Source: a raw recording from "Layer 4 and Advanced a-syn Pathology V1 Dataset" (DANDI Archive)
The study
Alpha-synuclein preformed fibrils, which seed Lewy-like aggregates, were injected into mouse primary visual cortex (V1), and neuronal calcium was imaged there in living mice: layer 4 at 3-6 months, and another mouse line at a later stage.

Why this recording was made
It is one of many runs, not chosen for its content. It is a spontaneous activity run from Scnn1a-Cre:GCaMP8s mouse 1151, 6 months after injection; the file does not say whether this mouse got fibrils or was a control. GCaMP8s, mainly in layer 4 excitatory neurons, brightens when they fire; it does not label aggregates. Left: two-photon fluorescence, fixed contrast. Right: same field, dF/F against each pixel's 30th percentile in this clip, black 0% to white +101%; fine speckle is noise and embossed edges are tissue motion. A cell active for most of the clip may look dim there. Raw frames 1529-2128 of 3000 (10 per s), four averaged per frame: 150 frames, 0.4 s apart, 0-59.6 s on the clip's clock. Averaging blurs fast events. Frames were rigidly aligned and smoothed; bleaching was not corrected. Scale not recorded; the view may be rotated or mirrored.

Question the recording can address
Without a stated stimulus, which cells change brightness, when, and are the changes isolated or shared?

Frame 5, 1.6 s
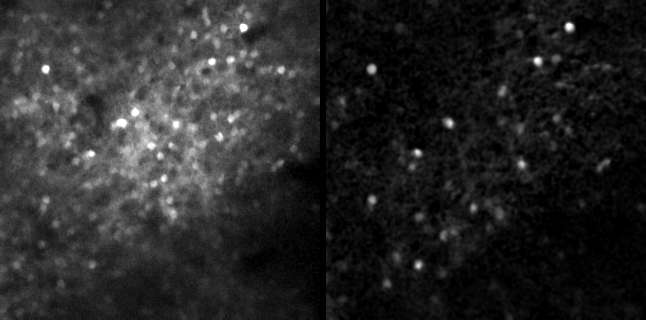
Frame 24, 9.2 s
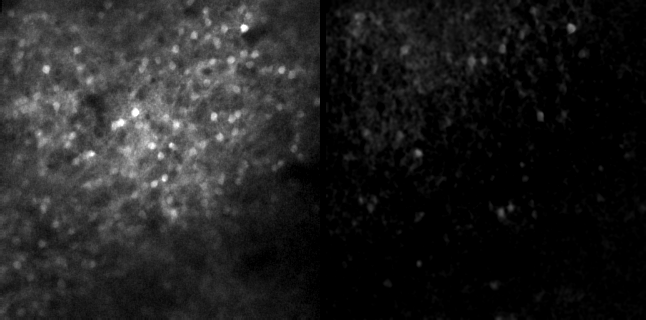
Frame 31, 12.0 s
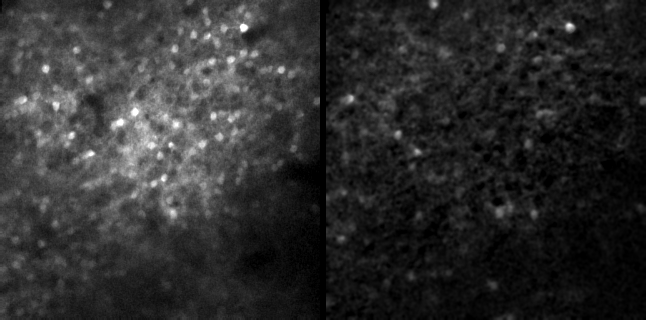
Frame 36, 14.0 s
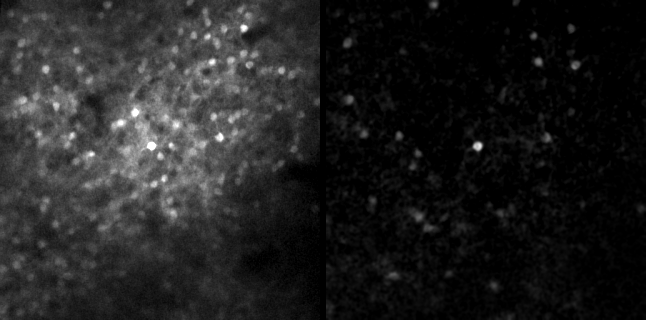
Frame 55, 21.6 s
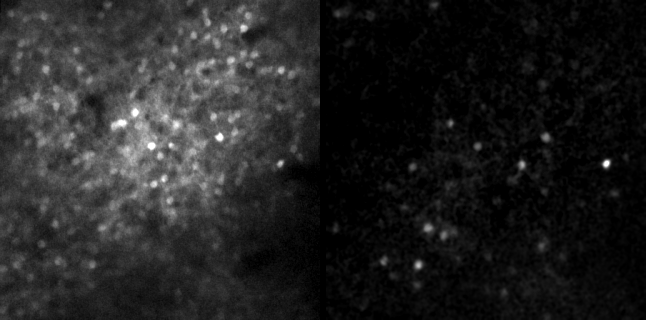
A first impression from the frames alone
Much the same scattered group of neurons is active at about 2–5 s, returns at about 18–30 s, and partly returns near 58–59.6 s. The sheets at 3.2–4.8 s and 20.4–28.8 s show largely the same distant cells raised. At 34–56 s most of them are silent and a different set (left edge, below the left-hand gap, lower-edge somata) is active. At 57.6–59.6 s the left central cell, the right-of-close-up cell and the topmost upper-right cell reappear, while the right-gap cell and the low left-half cell do not obviously return. The notes treat these bouts as staggered and mostly individual, so a slowly recurring ensemble lasting many seconds is not described there. Onsets within the group differ by seconds, so shared slow excitability or state (inference) fits better than one synchronous input. The main alternative is slow axial movement that brings the same cells back into the focal plane. With only two full appearances and one partial one, chance overlap is also possible.

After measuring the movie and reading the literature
Same scattered neurons brighten twice, seconds apart
In one minute of spontaneous activity in mouse visual cortex, 8 of the 15 neurons brightest in a first bout were again among the 15 brightest in a second bout about 15 seconds later; firing is the likelier cause, but slow movement of the tissue through focus could not be excluded.

The same scattered somata do brighten twice. Of the 15 strongest cells at 1.6-5.2 s, 8 are among the 15 strongest at 19.2-30 s, against 1.65 expected from circular shifts, and none is among the strongest at 35-56 s. Cells chosen in either bout are raised in the other, and allowing for the choice of windows leaves p = 0.01. A looser search gave p = 0.04 with a different pair of times. Four of the 15 first-bout cells do not pass threshold in the second, so the group is loose. The third appearance, at the end of the clip, involves 6 of 15 cells and is not above chance when cells are chosen from bout one.

Whether the cells fired together or moved into focus together is not settled. The needed test is an independent depth signal, and there is none. The substitute test came out against a simple firing account: background texture well away from all measured cells, read along an axis learned from later frames, follows the group with r = 0.73 in earlier frames, and this is spread over the field. Drift would do this; so would diffuse active neuropil, and other slow cells show it too (median 0.58 over 38 ROIs). On the other side, at the end of the clip the texture sits where it did in the first bout (0.69 and 0.72), yet the two strongest cells, bright then, are dark. Some cells join only one bout, brightening is soma-shaped, and the overall texture change is smaller than that of a 1 px sideways shift. I put firing at about 55% and drift, alone or mixed, at about 30%.

The shared slow excitability or state proposed by the first reader is untested. Group brightness is nearly unrelated to image motion or background level, and no running or pupil record is available. Synuclein cannot be discussed, because the injection is not stated.

A comparable recurring group appears in 1 of 5 other movies by the stricter test and 2 of 5 by a looser one. A hint that the group existed two months earlier in this mouse is matched by a wrong-position control.

Averaging cannot create two bouts 10 s apart, but rigid alignment leaves depth drift in, and the 60 s excerpt cuts the first and last bouts. Recurring ensembles are known in layer 2/3 of mouse visual cortex, some for weeks (PMC8376248). What would be new is a layer-4, seconds-long example, and two appearances do not establish it.

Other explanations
1) Slow axial drift, alone or mixed with firing: about 30%. For: r 0.73 out-of-sample texture tracking, persistence after dropping strong pixels and spread over tiles; texture and cell similarity matrices agree at 0.88; hole-contrast pattern A1-A2 +0.26, A2-B -0.62; sharpness r -0.40 with the group; the right vessel's area r 0.47; a motion event near 5.6-6.4 s falls at the end of bout one. Against: A3 sits like A1 in texture with the strongest cells dark; dissociating cells; small total texture change; PMC7318612 notes somata about 10 um wide change relatively little with a few microns of z-motion. The texture link is not unique to this group: 38 active ROIs have median r 0.58, so any slow cell tends to show it. A fast-jitter depth proxy explained almost none of the change (at most 0.053 of 0.69), but its components carry only about 2% of variance each, so this is weak.
2) Chance overlap of slow independent cells: about 10%. Only two full bouts; window-corrected p = 0.01, looser search p = 0.04 with another pair.
3) Locomotion/arousal or shared visual input: versions of the firing account, untested. Group versus image motion r 0.19, versus background brightness r 0.08.
4) Synuclein effect: not testable; injection unknown.
5) Processing: four-frame averaging and 0.5 px smoothing cannot create two bouts separated by about 10 s. Rigid alignment cannot correct depth or local warp, so drift stays in. The 60 s excerpt (of 300 s) cuts bout one at its start and bout three at its end, so recurrence rate is unknown. The right-panel percentile baseline was avoided by measuring the left panel, which is 8-bit; clipping affects the central and top cells (up to 65% and 56% of soma pixels) and (194,35) partly (25%), not the low, gap, neighbour or right-of-close-up cells.

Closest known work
Nearest, PMC8376248 (opened, passages read): recurring spontaneous ensembles in awake mouse visual cortex by two-photon imaging, many stable for weeks. Same: the same cells coactive again without a stimulus. Differs: layer 2/3, 81 ms coactivity, 5 min sessions. What is left as new: only a layer-4-targeted, seconds-long, staggered example, seen twice.

PMC10781645 (opened, passages): ultraslow activity in visual cortex, suggested to reflect running speed, without oscillatory sequences. Differs: no recurring subset in layer 4.
PMC8643497 (opened, passages): fibril seeding, layer 2/3 of S1, more activity and whisking-related correlation, no difference in stationary correlation. Differs: no group identity.
PMC5030095 (opened, passages): locomotion responses in layers 2/3 and 4 of V1 depend on context.
PMC7318612 (opened, passages): z-motion artefacts, the main rival.
Abstract only: PMC11015011, PMC9197391.

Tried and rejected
- My first version put firing at 75%. The added far-texture test and its follow-up went against that, and I lowered it.
- The claim that the gap is structurally as near each bout as they are to each other holds for overall correlation (0.987, 0.987, 0.989) but not along the A2-B axis (gap 0.48, A1 0.72), so I no longer lean on it.
- On an axis learned from A1 minus gap, A2 is 0.57 and B 0.26: bouts partly share texture.
- Matching rec_16238912 to this field failed (r 0.096).
- Locally snapped matching to the 4-month movie gave 0.475; a global map gave 0.236 with a wrong-position control as high.
- Fast co-variation of group cells (0.40 overall, 0.47 around bout one, 0.18 in bout two): the higher values could be shared motion, so it does not favour firing.
- Two scripts failed and were rewritten.

